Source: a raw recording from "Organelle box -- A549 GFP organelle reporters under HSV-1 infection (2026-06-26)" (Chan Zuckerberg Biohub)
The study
Live A549 human lung adenocarcinoma cells, each well carrying one GFP-tagged organelle marker, are left uninfected or given mCherry-tagged herpes simplex virus 1 (HSV-1) at MOI 3 and imaged on a spinning-disk confocal.

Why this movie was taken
It is one of 32 infected fields (wells B4, C4) with the actin marker, alongside 9 uninfected fields (well A4); it was not chosen for what it shows. Four panels of one field: top left, GFP-tagged ACTB (actin cytoskeleton); top right, label-free phase reconstructed from brightfield, one plane; bottom left, the virus's mCherry, which fills infected cells, one plane; bottom right, Hoechst (DNA), one plane. Seven frames, at 0, 3, 6, 9, 12, 15 and 18 h after virus was added; 0.352 µm per pixel. GFP is a maximum projection that may not span the whole cell depth. Fluorescence is shown at fixed contrast with gamma 0.7, and the brightest parts can saturate. Bleaching, drift and focus are uncorrected. Cells can move, divide or detach unseen between frames, and fields of one well may overlap.

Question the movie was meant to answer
Over 18 h after virus is added, what, if anything, changes in the actin reporter, cell shape, viral mCherry and DNA stain, and when?

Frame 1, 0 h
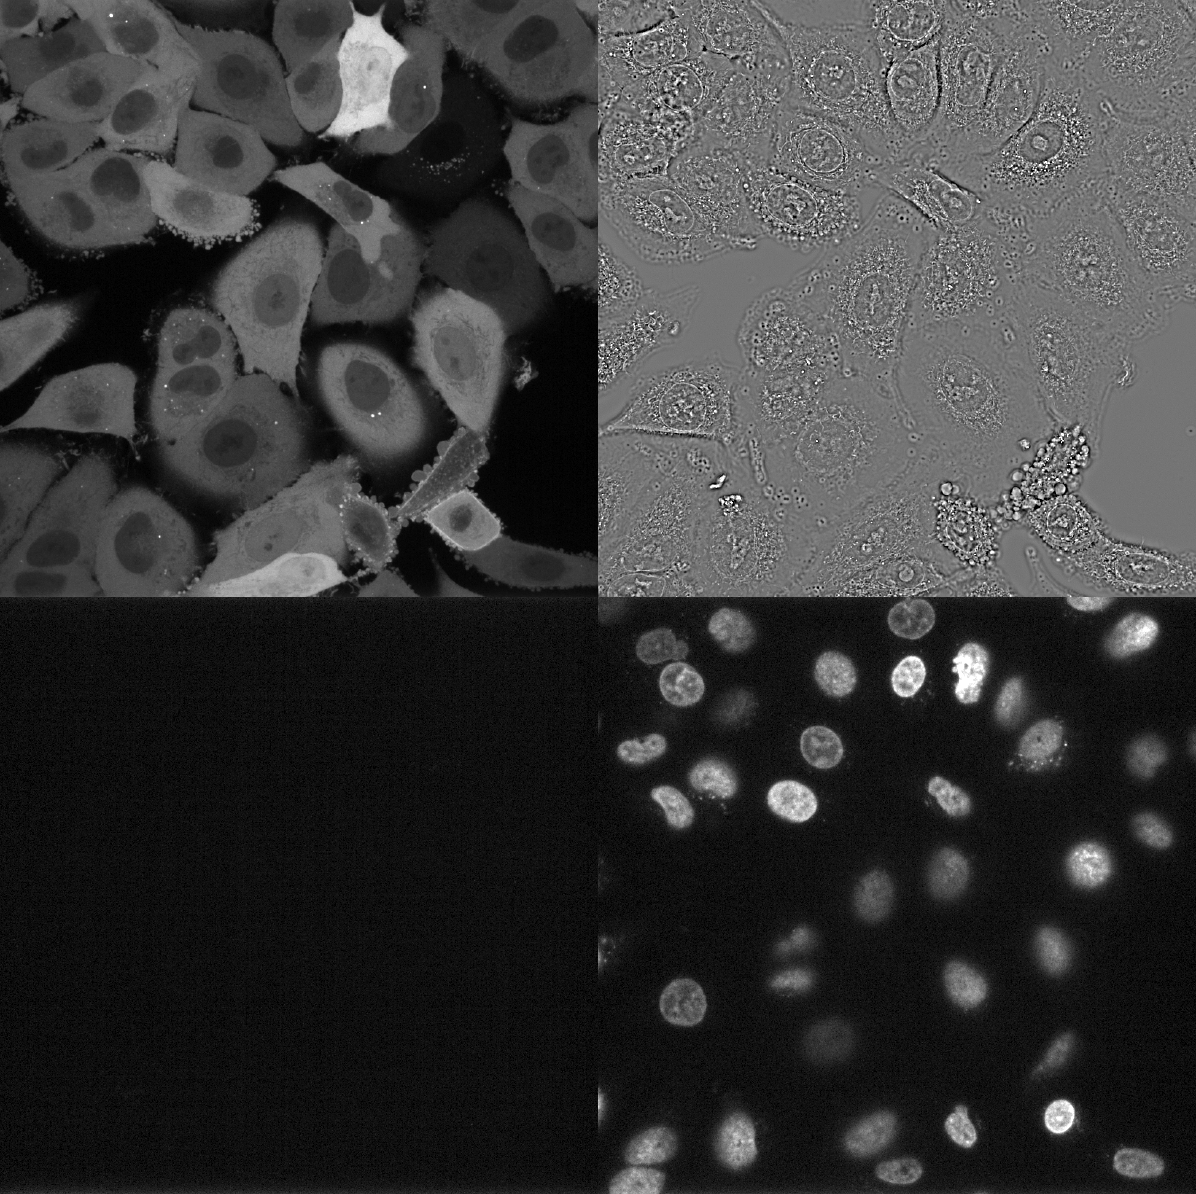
These A549 cells form a loose epithelial sheet, and actin helps set their shape. Monomers cycle into filaments that build the cortex, support protrusions and, with myosin, generate tension at adhesions. HSV-1 normally fuses with the cell, delivers its capsid to a nuclear pore and transcribes its DNA in the nucleus, then replicates there in compartments that displace host chromatin. The experiment asks whether actin and cell shape change as this programme runs, with mCherry reporting viral gene expression. At MOI 3, Poisson statistics would leave about 5% of cells without an infectious particle.

At 0 h no cell shows mCherry, as expected before viral genes are expressed. Most cells are flat and well spread, with oval, textured interphase nuclei. ACTB-GFP fills the cytoplasm diffusely and is weaker in most nuclei, with few distinct stress fibres. Much of it is therefore probably unpolymerised actin, although a projection could blur fine filaments. Small protrusions and beads fringe some free edges, and reporter level varies greatly between neighbours, so each cell is best compared with itself.

A small group beside the open space is already narrow, granular and covered in blebs. Viral gene expression cannot explain this so early, so these cells were probably stressed or dying beforehand, and later blebbing alone will not prove infection.

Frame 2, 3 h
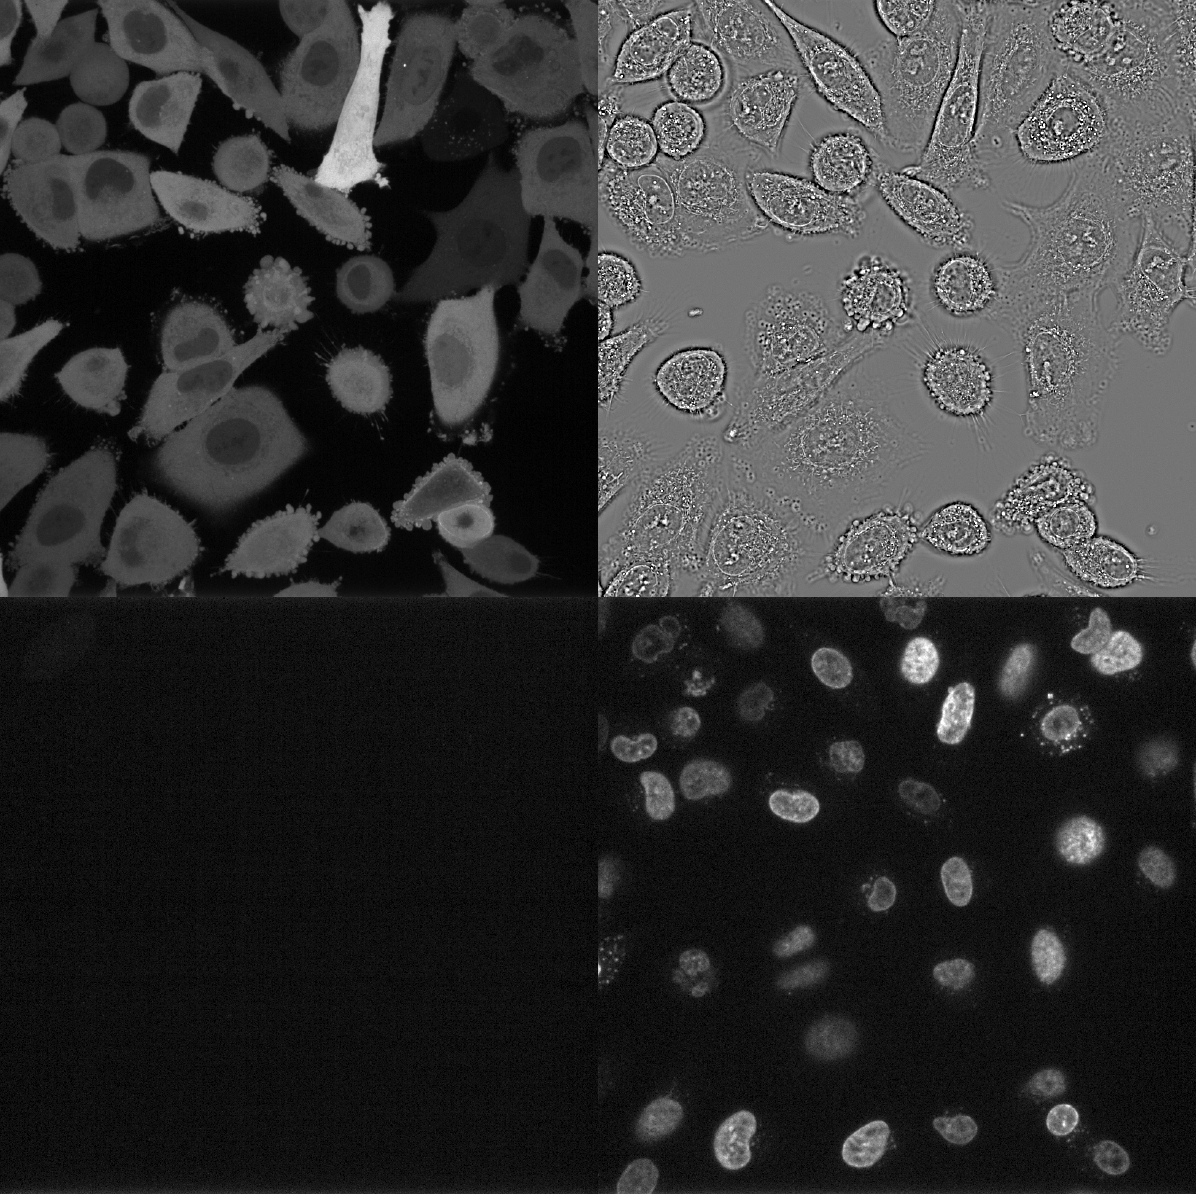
Many cells are pulling in their edges and losing contact with their neighbours, so cell cover falls from about 77% to 60% of the field. About a dozen have become round or compact, some with thin radial processes, probably retraction fibres still held at old adhesions. Others carry crowns of blebs, where pressure pushes membrane off a weakened or contracting cortex. ACTB-GFP shows no new stress fibres, and its nuclear shadow is fading as cells thicken. Most rounded cells keep an interphase-like nucleus, so mitosis does not explain the change.

The response is uneven: several cells stay flat and one strongly expressing cell has stretched into a spindle. mCherry is barely above background, in one cell at the field's upper corner. That cell's lobed nucleus, filled at 0 h, already has paler interiors inside chromatin edges, so early replication may have begun there. A few other nuclei look broken up, perhaps from early death or focus.

Contraction thus precedes detectable reporter in most cells. Uninfected fields instead spread over these hours (41% cover to 48-53%), so light alone does not cause it. HSV-1 entry signalling or immediate-early proteins could loosen adhesions, but other components of the inoculum are not excluded.

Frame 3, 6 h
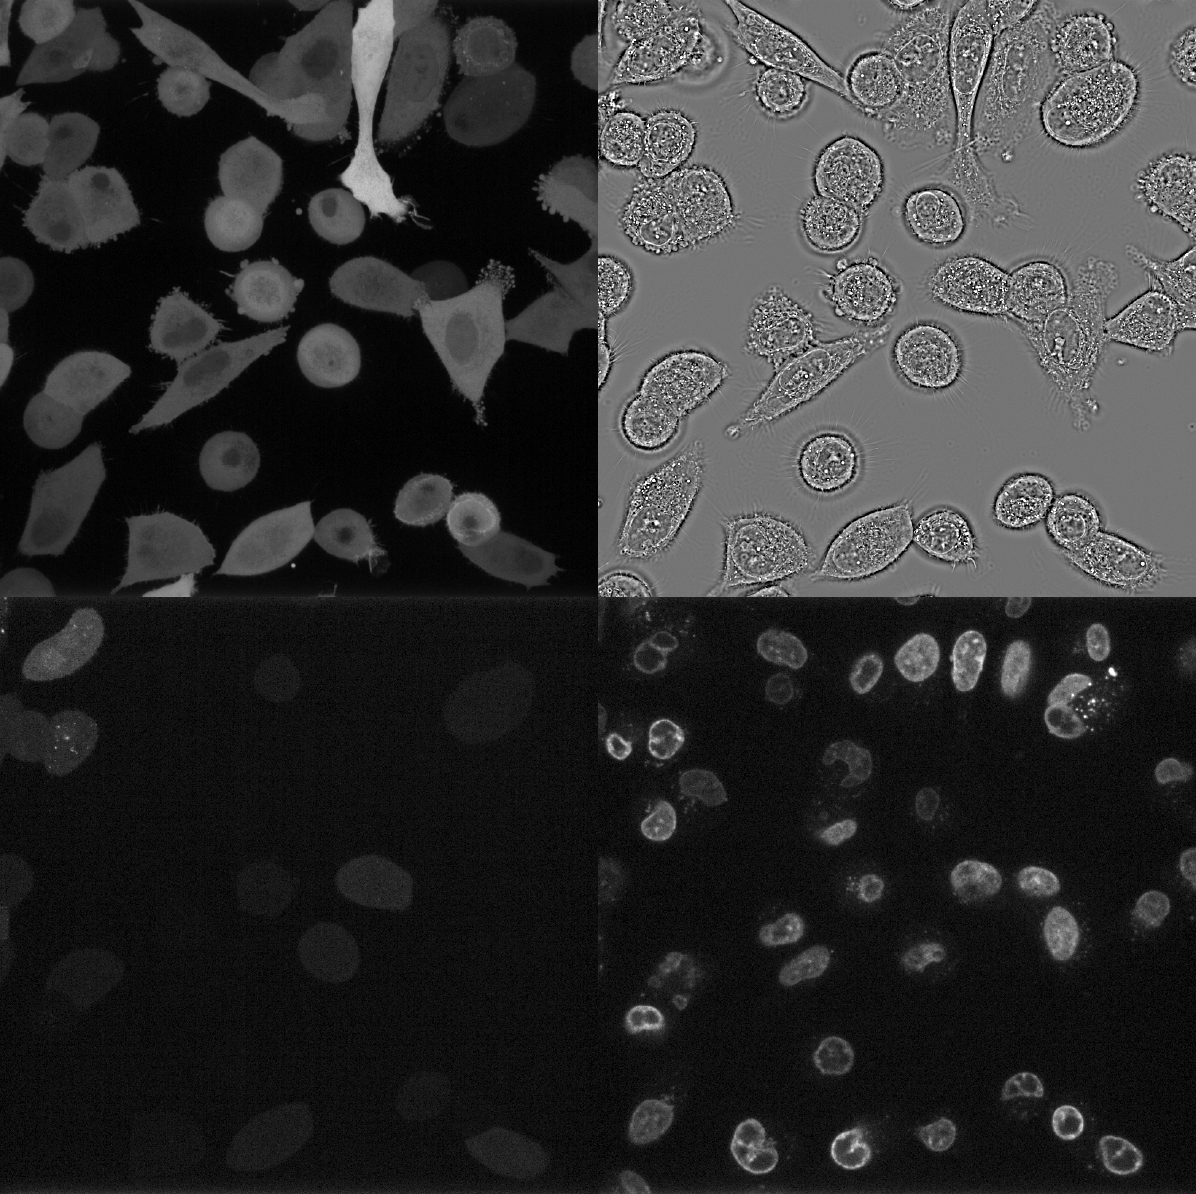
Viral gene expression is now detectable in about fifteen cells, and the nuclei are being reorganised with it. mCherry is faint in most and strongest in two cells near the field's upper corner, one of which already holds mCherry puncta. In several mCherry-positive cells along the lower edge, chromatin that was evenly textured at 3 h now lies as a rim or partition around Hoechst-poor spaces. This fits viral replication compartments pushing host DNA aside; in other cells ICP4-marked compartments enlarge and displace chromatin from about 4 h (PMC6832731).

Contraction has spread, and cell cover is down to about 44%. One broad, flat cell has apparently become a sphere ringed by fine retraction fibres; its nucleus is rimmed although mCherry is not detectable, so chromatin change can precede visible reporter. Several bleb-crowned cells are now smooth, so their blebbing was reversible and probably not terminal. ACTB-GFP still shows no stress fibres. Its median nuclear signal has risen from 0.57 of the cytoplasmic level at 0 h to about 0.9, probably because thicker cells project more cytoplasm over the nucleus.

The bright spindle and several spread cells lack mCherry and keep filled nuclei; whether they escaped infection or merely lag is not yet clear.

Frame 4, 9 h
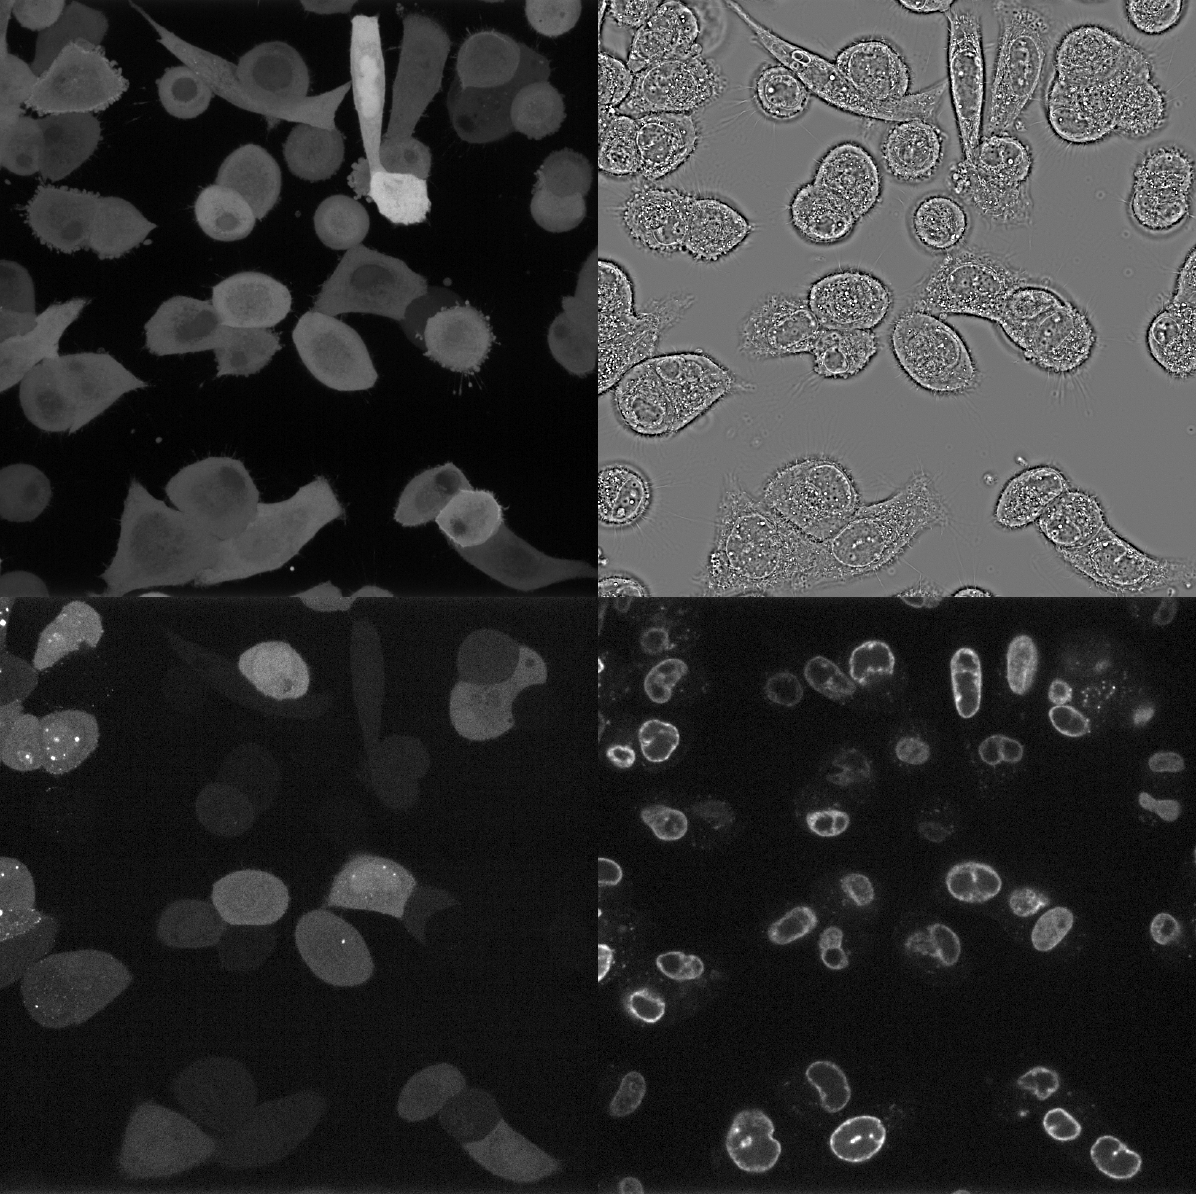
Most cells are now expressing viral genes, and replication is probably well under way: mCherry has brightened and spread to over twenty cells, at very uneven levels, and several contain bright puncta of unknown nature. More nuclei carry chromatin as a thin rim around a Hoechst-poor interior. Two along the lower edge have enlarged in section, from about 240 to 330 and 165 to 265 µm², as expected if replication compartments grow and the cells re-flatten.

Expression rates diverge between neighbours. A lower-edge cell that was among the brighter ones at 6 h has hardly changed, while the fainter cell beside it has risen about tenfold and overtaken it.

Cell shape does not follow this programme simply. An mCherry-positive oval cell near the centre has flattened into a polygon while its signal rose, a nearby sphere has become lens-shaped, and lower-edge cells have spread and rejoined. Infected cells can therefore still rebuild protrusions and adhesions. Conversely, a triangular spread cell has apparently rounded into a bleb-fringed ball without detectable mCherry.

The bright spindle now has faint mCherry and rimmed chromatin yet remains elongated, so it was lagging at 6 h and infection need not round a cell. ACTB-GFP remains diffuse, without new stress fibres.

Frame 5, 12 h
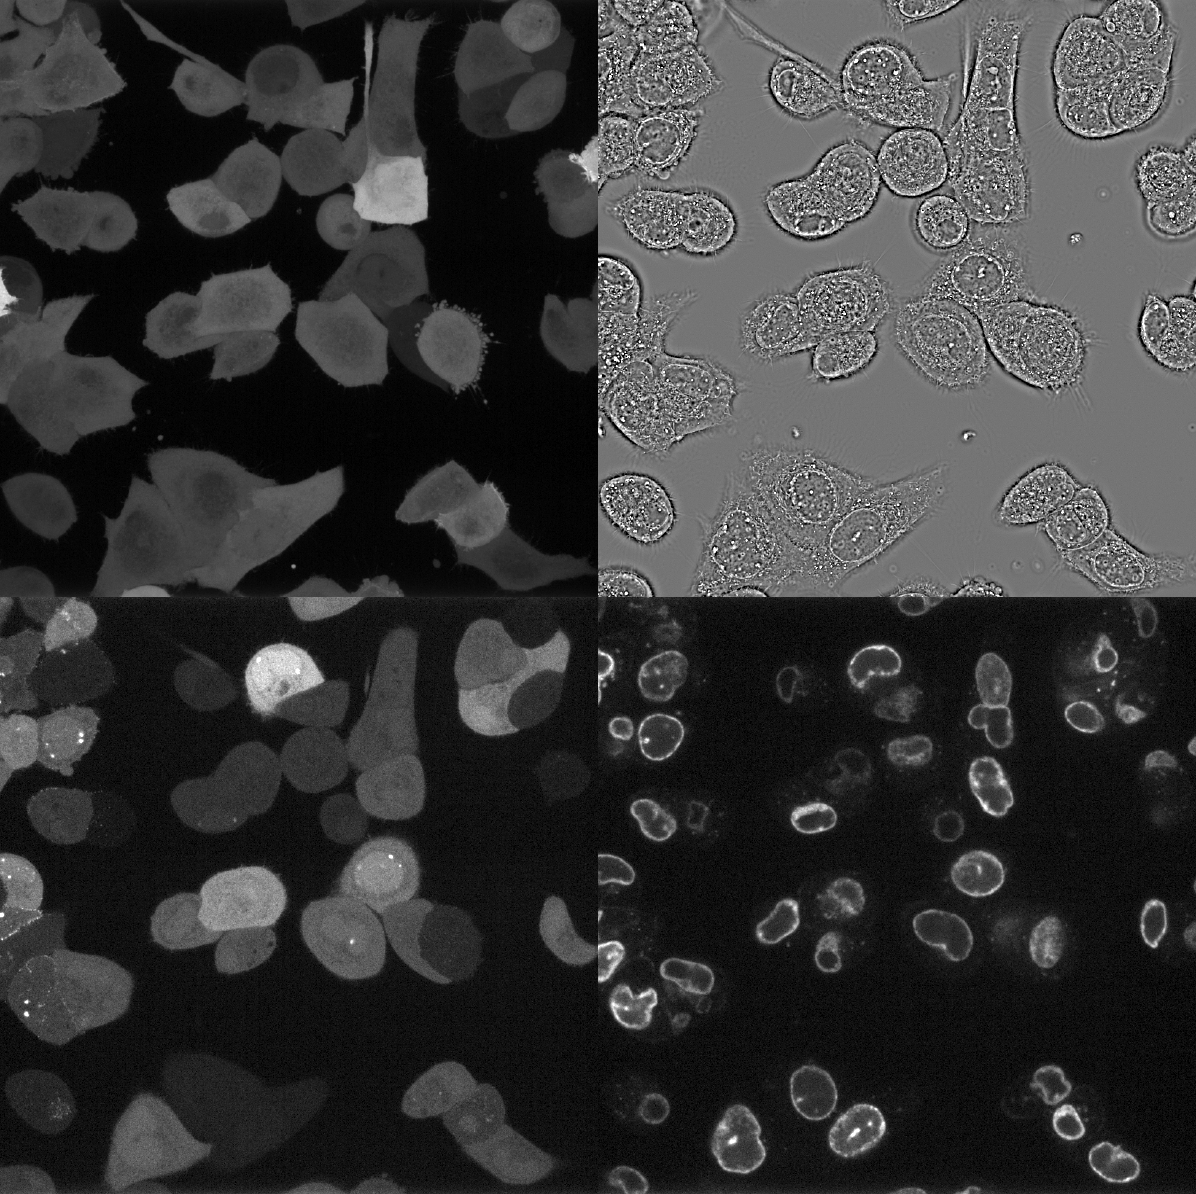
Viral gene expression is still climbing while many infected cells re-spread and move, so the 3-6 h contraction was not terminal rounding. Recovery is only partial: cell cover has risen from about 44% to 50%, against 77% at the start. mCherry has risen in most cells and reached several that were barely detectable. It is strongest in a rounded cell near the top, which has gained puncta, and one central cell concentrates it in the nucleus.

More nuclei are smooth chromatin rims around Hoechst-poor interiors. One lower-edge nucleus has filled out from a bean to an oval, probably as its replication compartment expanded.

Near the centre, the mCherry-positive oval cell has become a polygon. The bright spindle has shifted its rimmed nucleus and body into its broad end, leaving a thin tail; this infected cell probably retains working actomyosin. A second spindle has shortened similarly.

The bleb-fringed ball has elongated and partly re-spread. Its mCherry is now weak but detectable while its nucleus is still textured and filled, so its blebbing came before advanced infection. ACTB-GFP shows no new stress fibres. In re-spread lower-edge cells its nuclear shadow is partly back, as expected if thickness had hidden it.

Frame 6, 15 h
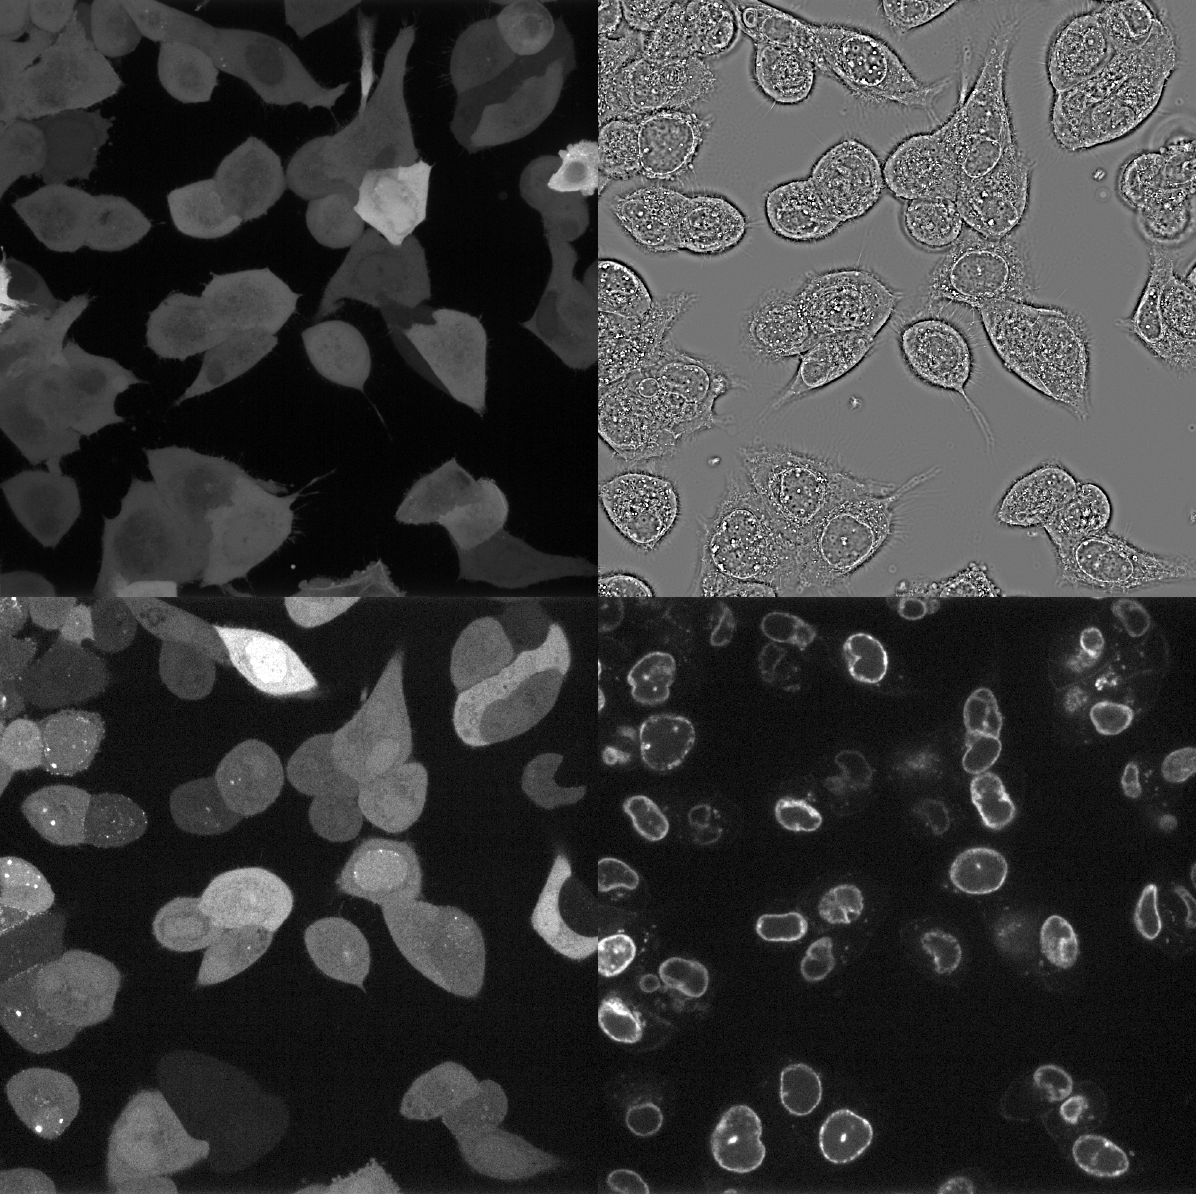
Late viral gene expression now runs alongside cell shape changes in both directions. The brightest mCherry cell, round at 12 h, has stretched into a spindle with mCherry concentrated in its oval, rimmed nucleus, so strong expression has not blocked spreading. A central mCherry-positive polygon has instead contracted into a small oval with one long tail, probably a retraction fibre at its last adhesion. A faintly positive spread cell at the lower edge has also withdrawn its point, leaving fine fibres.

The former bleb-fringed ball has flattened into a triangle, its mCherry has more than tripled, and its filled nucleus has become a rim with cleared areas. Its infection advanced hours after its blebbing, perhaps through slow onset or spread from neighbours. The cell against it now has a similar mCherry level, yet ACTB-GFP still differs about fourfold across their border, so the two have not mixed cytoplasm.

More cells contain mCherry puncta, and in one they line the nuclear edge; their composition is unknown. ACTB-GFP stays mostly diffuse, although one mCherry-positive cell at the lower edge has thin bright bundles along its sides, beneath a fringe of blebs, suggesting local actin filament bundling.

